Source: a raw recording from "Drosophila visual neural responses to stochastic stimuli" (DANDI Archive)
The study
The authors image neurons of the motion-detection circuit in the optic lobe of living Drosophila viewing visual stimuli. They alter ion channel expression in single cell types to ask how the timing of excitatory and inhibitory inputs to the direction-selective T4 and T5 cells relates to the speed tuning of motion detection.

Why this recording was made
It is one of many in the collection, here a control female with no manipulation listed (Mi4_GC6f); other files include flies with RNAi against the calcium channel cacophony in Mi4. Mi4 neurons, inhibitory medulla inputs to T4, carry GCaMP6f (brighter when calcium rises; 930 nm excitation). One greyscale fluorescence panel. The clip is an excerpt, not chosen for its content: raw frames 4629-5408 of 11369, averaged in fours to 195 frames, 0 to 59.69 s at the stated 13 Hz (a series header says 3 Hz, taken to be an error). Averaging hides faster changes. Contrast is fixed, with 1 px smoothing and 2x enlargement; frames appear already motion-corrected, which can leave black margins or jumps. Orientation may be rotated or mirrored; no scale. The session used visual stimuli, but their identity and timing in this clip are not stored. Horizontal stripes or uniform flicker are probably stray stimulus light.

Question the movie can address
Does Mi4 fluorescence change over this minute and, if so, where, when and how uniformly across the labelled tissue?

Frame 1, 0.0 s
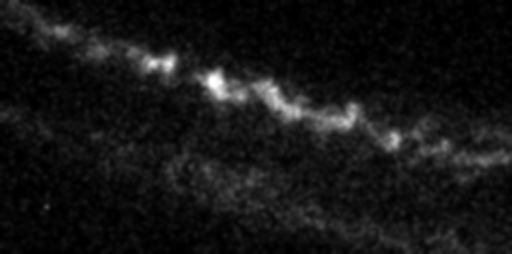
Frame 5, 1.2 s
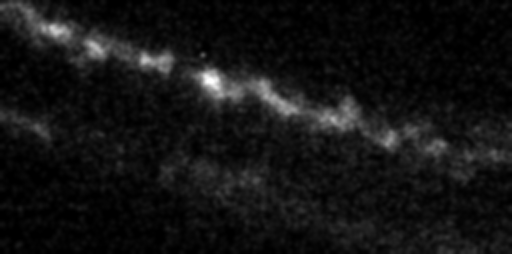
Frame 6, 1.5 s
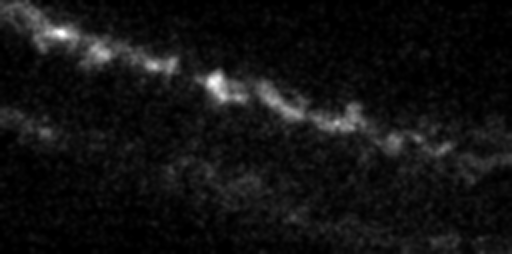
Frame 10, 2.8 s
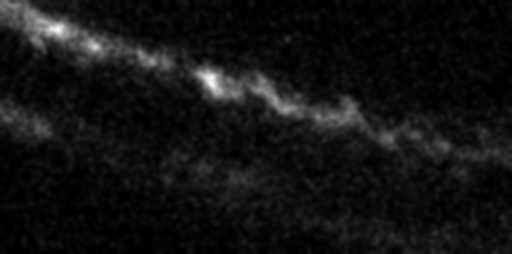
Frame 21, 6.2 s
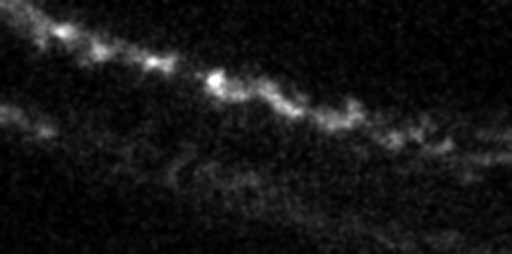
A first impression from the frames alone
Two adjacent groups of Mi4 columns alternate in antiphase every ten seconds, with a fixed boundary in both arbor layers. Seen: near-end clumps and the nearby second-band patch are bright when all other columns are dim, and the reverse, through six switches (compare 4.9 with 8.3 s, 56.0 with 57.8 s). Clumps keep nearly the same places. Known: Mi4 responds to brightening with sustained depolarization, so a light step acting only on receptive-field centres should drive all columns the same way. Inference: the division follows visual space, through a patterned stimulus or surround suppression of columns beyond the stimulated region. The background explains neither the split nor its period.

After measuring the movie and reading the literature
Flicker brightens some Mi4 columns, dims their neighbours
In one fly, faint stray light shows periods of probable visual flicker alternating with steady light every five seconds, and in each flicker period most Mi4 tissue brightens while a neighbouring block dims, with a border that hardly moves.

The tests that would establish the cause, namely stimulus alignment, receptive-field maps, darkness and a red marker, cannot be run on these files. What follows is a firm observation in one fly with an inferred cause.

Along the two Mi4 bands, 25 of 32 pieces rise and 6 fall in 5 of 5 complete cycles; one border piece is mixed. Near and far groups are opposed (r = -0.88), and the near ends of the two bands agree (+0.95). The border stays within 9 px. Wrong periods give no such pattern. Frames do shift by up to 4.5 px, but the two states differ by 0.4 px at most and their texture is nearly the same.

The reader thought that the background did not explain the period. Its mean hardly does, but its fluctuation does: it is larger in one half of all 5 cycles here and all 27 in the other movies. I infer stray light from flicker for about 5 s, then steady light for about 5 s. The light-step premise of the reader is therefore probably wrong, whereas dependence on visual space and surround suppression remain reasonable.

During the flicker, the near group is lower one averaged frame after a brighter background (r = -0.51; negative in 4 of 5 blocks), robust to detrending and motion regression. The larger group is positive at that lag (+0.32; 4 of 5) but reverses at the next (-0.38), and weakens to +0.12 with one background region. Surround suppression of columns looking past the stimulus edge is my first choice, at about 50%. Against it, the dimming group of rec_15982164 follows the background positively in 6 of 6 blocks, and only 1 of 5 other movies, the RNAi fly, has a comparable two-signed split. Patterned stimulation and contrast gain remain possible.

Could processing produce it? Four-frame averaging dulls and aliases fast flicker, and so limits lags and onset times; it cannot give two fixed opposite-signed groups over 5 s. Fixed contrast, gamma and smoothing act alike on all times. A single optical plane leaves a small axial shift possible. The excerpt is 780 of 11369 raw frames, so persistence through the session is untested.

The source paper could not be read beyond its abstract. The nearest opened paper, PMC8371135, reports a few Tm9 cells with reversed full-field responses and attributes them to receptive fields outside the screen. Left as new is one Mi4 example with a contiguous block and matching border in two bands. It is mainly useful as a caution in selecting columns, and as a way to recover block timing from stray light.

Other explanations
1) Patterned stimulus, with each part responding through its own centre (about 25%). For: split follows tissue position. Against: near group falls below its steady level and is inversely related to the common background; layout unknown, so not tested.
2) Contrast adaptation or gain control, or rectification that differs across the field (about 15%). For: rec_15982164 dims on average while following light positively in 6 of 6 blocks. Against: does not itself give a narrow fixed border.
3) Two labelled cell types or different driver expression (about 3%). Against: both bands split at one border each; not tested directly.
4) Focus or lateral movement locked to the stimulus (about 2%). Against: texture and mean shifts. A small axial shift is not fully excluded without a red marker; between-state texture is slightly below within-state.
5) Stray light or display processing (<2%). Against: opposite signs, unchanged by background subtraction.
6) Intrinsic rhythm (about 1%). Against: the background fluctuates on the same cycle in 6 of 6 movies.
The remainder is unassigned.

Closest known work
PMC8371135 (opened) is nearest: in Tm9, a few cells give the reverse response to full-field flashes, 'likely because their receptive fields are positioned outside the boundaries of the screen', citing an earlier paper. Same: opposite-signed responses under one stimulus, and the proposed cause. Differs: Tm9 of the OFF pathway, flashes, few cells. Left as new: Mi4, a sustained change during probable flicker, and a contiguous block with matching borders in two bands, in one fly.
PMC8891015 (opened): Mi4 voltage correlates positively with luminance; cells near the screen edge were excluded to cover the full surround. Same cell; no inverted Mi4 group in the passages read.
PMC13211874 (opened): discusses C2 as a possible source of centre-surround inhibition and says C2 contacts L5, the main input to Mi4; a possible mechanism only.
PMC11450186 (opened): local spatial pooling in luminance gain control of other cells; distant.

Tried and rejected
Row-stripe size was a weak monitor (p=0.016 main; not significant in two or more others), so high-pass background variance was used. The first block search failed in three movies through log of zero, repaired in a check. Rejected: dimming always means inversion to light (rec_15982164); the split is common to flies; movement or stray-light mixing explains the main split. The lag result was rerun with five detrending windows, background from upper and lower halves, and motion regression: the near result holds in sign throughout; the large-group result is less stable. Not possible: stimulus alignment, receptive-field mapping, darkness, red marker.

